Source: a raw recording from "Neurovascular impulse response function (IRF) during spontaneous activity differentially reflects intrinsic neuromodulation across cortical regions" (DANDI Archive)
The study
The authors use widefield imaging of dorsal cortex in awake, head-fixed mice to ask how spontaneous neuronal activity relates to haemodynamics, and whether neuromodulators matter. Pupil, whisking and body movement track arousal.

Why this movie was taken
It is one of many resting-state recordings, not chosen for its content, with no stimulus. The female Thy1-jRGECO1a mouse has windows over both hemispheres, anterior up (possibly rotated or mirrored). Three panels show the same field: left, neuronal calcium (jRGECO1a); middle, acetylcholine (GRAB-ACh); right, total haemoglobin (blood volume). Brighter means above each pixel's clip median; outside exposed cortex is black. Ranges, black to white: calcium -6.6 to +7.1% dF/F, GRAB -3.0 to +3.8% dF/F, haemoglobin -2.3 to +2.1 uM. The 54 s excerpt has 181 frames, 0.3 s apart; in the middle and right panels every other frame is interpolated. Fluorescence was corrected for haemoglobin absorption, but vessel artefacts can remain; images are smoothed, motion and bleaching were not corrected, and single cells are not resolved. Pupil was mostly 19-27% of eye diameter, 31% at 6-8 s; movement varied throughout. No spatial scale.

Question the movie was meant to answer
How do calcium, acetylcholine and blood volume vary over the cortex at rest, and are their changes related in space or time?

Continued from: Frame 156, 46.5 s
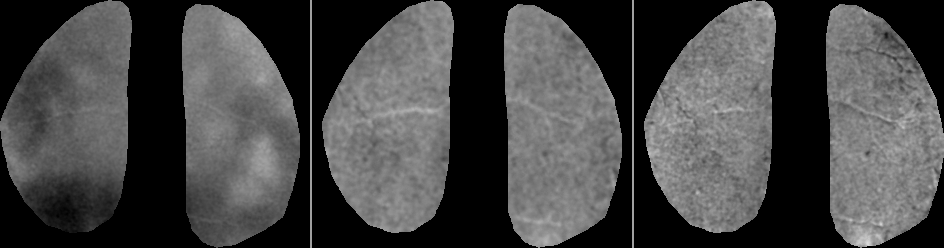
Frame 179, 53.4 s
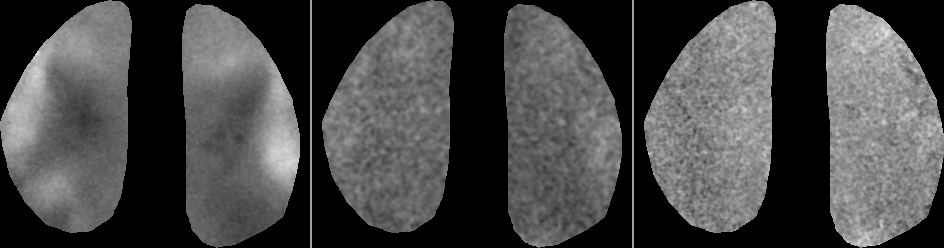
Pyramidal neurons end this interval in mirrored lateral bursts, after alternating with three cholinergic pulses of falling size. With acetylcholine slightly low at 47.1–47.4 s, anterolateral cortex fires on both sides with deep silence behind, a pattern still present at 47.7 s. By 48.0 s acetylcholine is high, calcium is broad and posterior-central, and midline vessels empty, probably with movement. The even pattern thus arrives with the pulse.

With acetylcholine low, the anterolateral burst returns at 49.5–49.8 s. A second pulse follows at 50.4 s, again strongest anteromedially in one hemisphere, with calcium fairly even. As it fades, both lateral edges fire at 50.7 s, one much more strongly, and by 51.0 s both posterior poles, perhaps visual cortex, are silent. After a weaker pulse at 52.2 s, mirrored lateral bands flank low mid-cortex at 53.4 s, again suggesting shared thalamic or callosal drive.

Acetylcholine is lowest posteriorly at 51.0 s and faintly raised beneath one lateral band at 53.4 s, echoing calcium. Local release or optical crosstalk could explain this.

Blood volume peaks anterolaterally at 50.4 s on the side with the stronger 49.5 s burst, 0.9 s later, and at 51.0 s opposite, with a smaller rise across the rest of cortex. Local coupling is plausible alongside a shared vascular drive.

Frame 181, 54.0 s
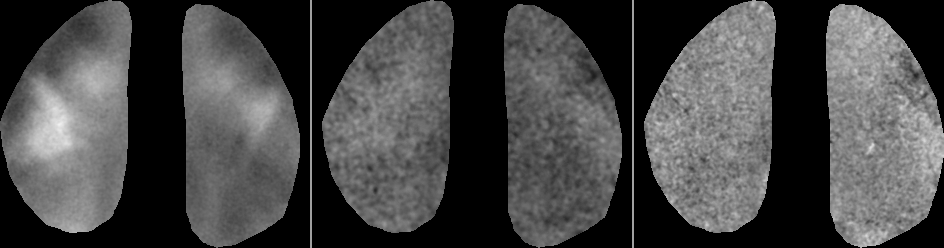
Pyramidal activity moves inward from the lateral edges on both sides while acetylcholine stays near or slightly below median. In one hemisphere the edge is already low by 53.7 s, and an oblique band fires medial to it, becoming a strong lateral-to-mid-cortical patch by 54.0 s. The opposite edge is strongest at 53.7 s, then gives way to a smaller inward patch about 0.3 s behind its partner. Both anterolateral margins fall low. A travelling wave is plausible, as is shared thalamic or callosal drive recruiting neighbouring somatosensory areas with unequal delay.

Lateral blood volume on the side of the later edge burst is raised but has hardly changed since 52.8 s, so it cannot yet be a response to the 53.7 s burst; the other edge shows no comparable rise. Faint lateral acetylcholine persists there after calcium falls, and its dark anterolateral patch matches low blood volume, so haemoglobin residue contributes at least part of this local pattern.

Overall, calcium is fast and local, but its cortex-wide average rises and falls with broad cholinergic pulses. Blood volume follows firing only partly.

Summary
Pyramidal neurons, cholinergic input and blood vessels share this cortex but work on different scales. Pyramidal neurons fire in local bursts lasting a few tenths of a second, separated by pauses. Many bursts are mirrored across hemispheres, as in the anterolateral bursts at 32.4 s; matching areas correlate at about 0.5 (lateral) to 0.9 (posterior-central). Others are one-sided, as at 21.3 s. Shared thalamic or callosal drive probably links the two sides. Near cortex-wide silences come at 15.0, 30.3–30.9 and 40.2 s, each with low acetylcholine.

Acetylcholine rises across most of cortex in repeated pulses: 1.2, 4.8–6.6, 9.6, 13.2, 21.0–21.6, 26.4–28.8 (three peaks), 33.6, 39.0, 44.4–45.6, 48.0 and 50.4 s, with smaller ones between. Basal forebrain axons probably release it during movement and arousal: over two-second periods it follows whisking (r about 0.76) and body movement (0.61), as cholinergic axons do in other mice (PMC10238096). Pyramidal activity then usually becomes more even and posterior-central. Strong lateral bursts are commoner at low acetylcholine, with exceptions at 21.3 and 27.9 s.

Blood volume sometimes rises about a second after local firing, at 1.2 and 33.6 s, but usually spreads wider. Midline vessels empty repeatedly, mostly when posterior-central cortex fires, probably as veins drain during movement, as reported at locomotion onset (PMC11931294).

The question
The movie answers this partly. Calcium varies most sharply in space and time, acetylcholine broadly over about 0.6–2 s, and blood volume diffusely. Averaged over cortex, calcium and acetylcholine rise and fall together (r about 0.7 without clear lag; chance stays below about 0.25), and posterior-central cortex follows acetylcholine best. A similar relation appears in a second recording of this mouse (0.5) and in another mouse (0.7). Local lateral bursts do not follow this rule. Blood volume follows average calcium by about 0.3–0.6 s (r about 0.4–0.6), but the second recording of this mouse shows little of it (0.2). Maps of calcium resemble maps of blood volume 0.6–1.2 s later only weakly (r about 0.27, though above chance). At 33.6 s the anterolateral rise is clear, while the silence at 30.6 s leaves no posterior fall. Acetylcholine maps also resemble simultaneous blood-volume maps, so haemoglobin residue matters locally. With acetylcholine and blood volume sampled every 0.6 s, the clip establishes neither order nor cause.

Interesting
1. Mirrored bursts recruit the hemispheres unequally (12.6, 54.0 s) or on one side only (21.3 s). Callosal gain may vary with local excitability. The variability is clear, its cause uncertain. Test: silence one side or the callosum optogenetically while imaging faster.

2. Posterior-central firing and midline venous emptying occur together (4.8, 18.0, 28.8, 35.4, 48.0 s; r about -0.78 for midline relative to the rest of cortex), even at 35.4 s with acetylcholine low. Hindlimb or trunk movement could produce both, the firing through sensation and the emptying mechanically. Confidence is moderate, because movement is known only in two-second averages and brain motion is uncorrected. Test: align both to single movements using full-rate accelerometer and video. By contrast, the one-sided anteromedial acetylcholine hotspot recurs in this mouse's other recording but is nearly symmetrical in another mouse, so uneven sensor expression or optics is a likelier cause than lateralised release.

3. Adjacent cortex fires and pauses in close sequence (31.2–33.0, 54.0 s), sometimes suggesting inward or backward waves, but anterolateral and lateral areas show no consistent leader and alternate at 31.2–33.0 s. About a quarter of lateral calcium variance is faster than 1 Hz, near the sampling limit, so apparent direction could be misleading. Test: use faster imaging with laminar electrodes and interneuron recordings, with motion corrected.

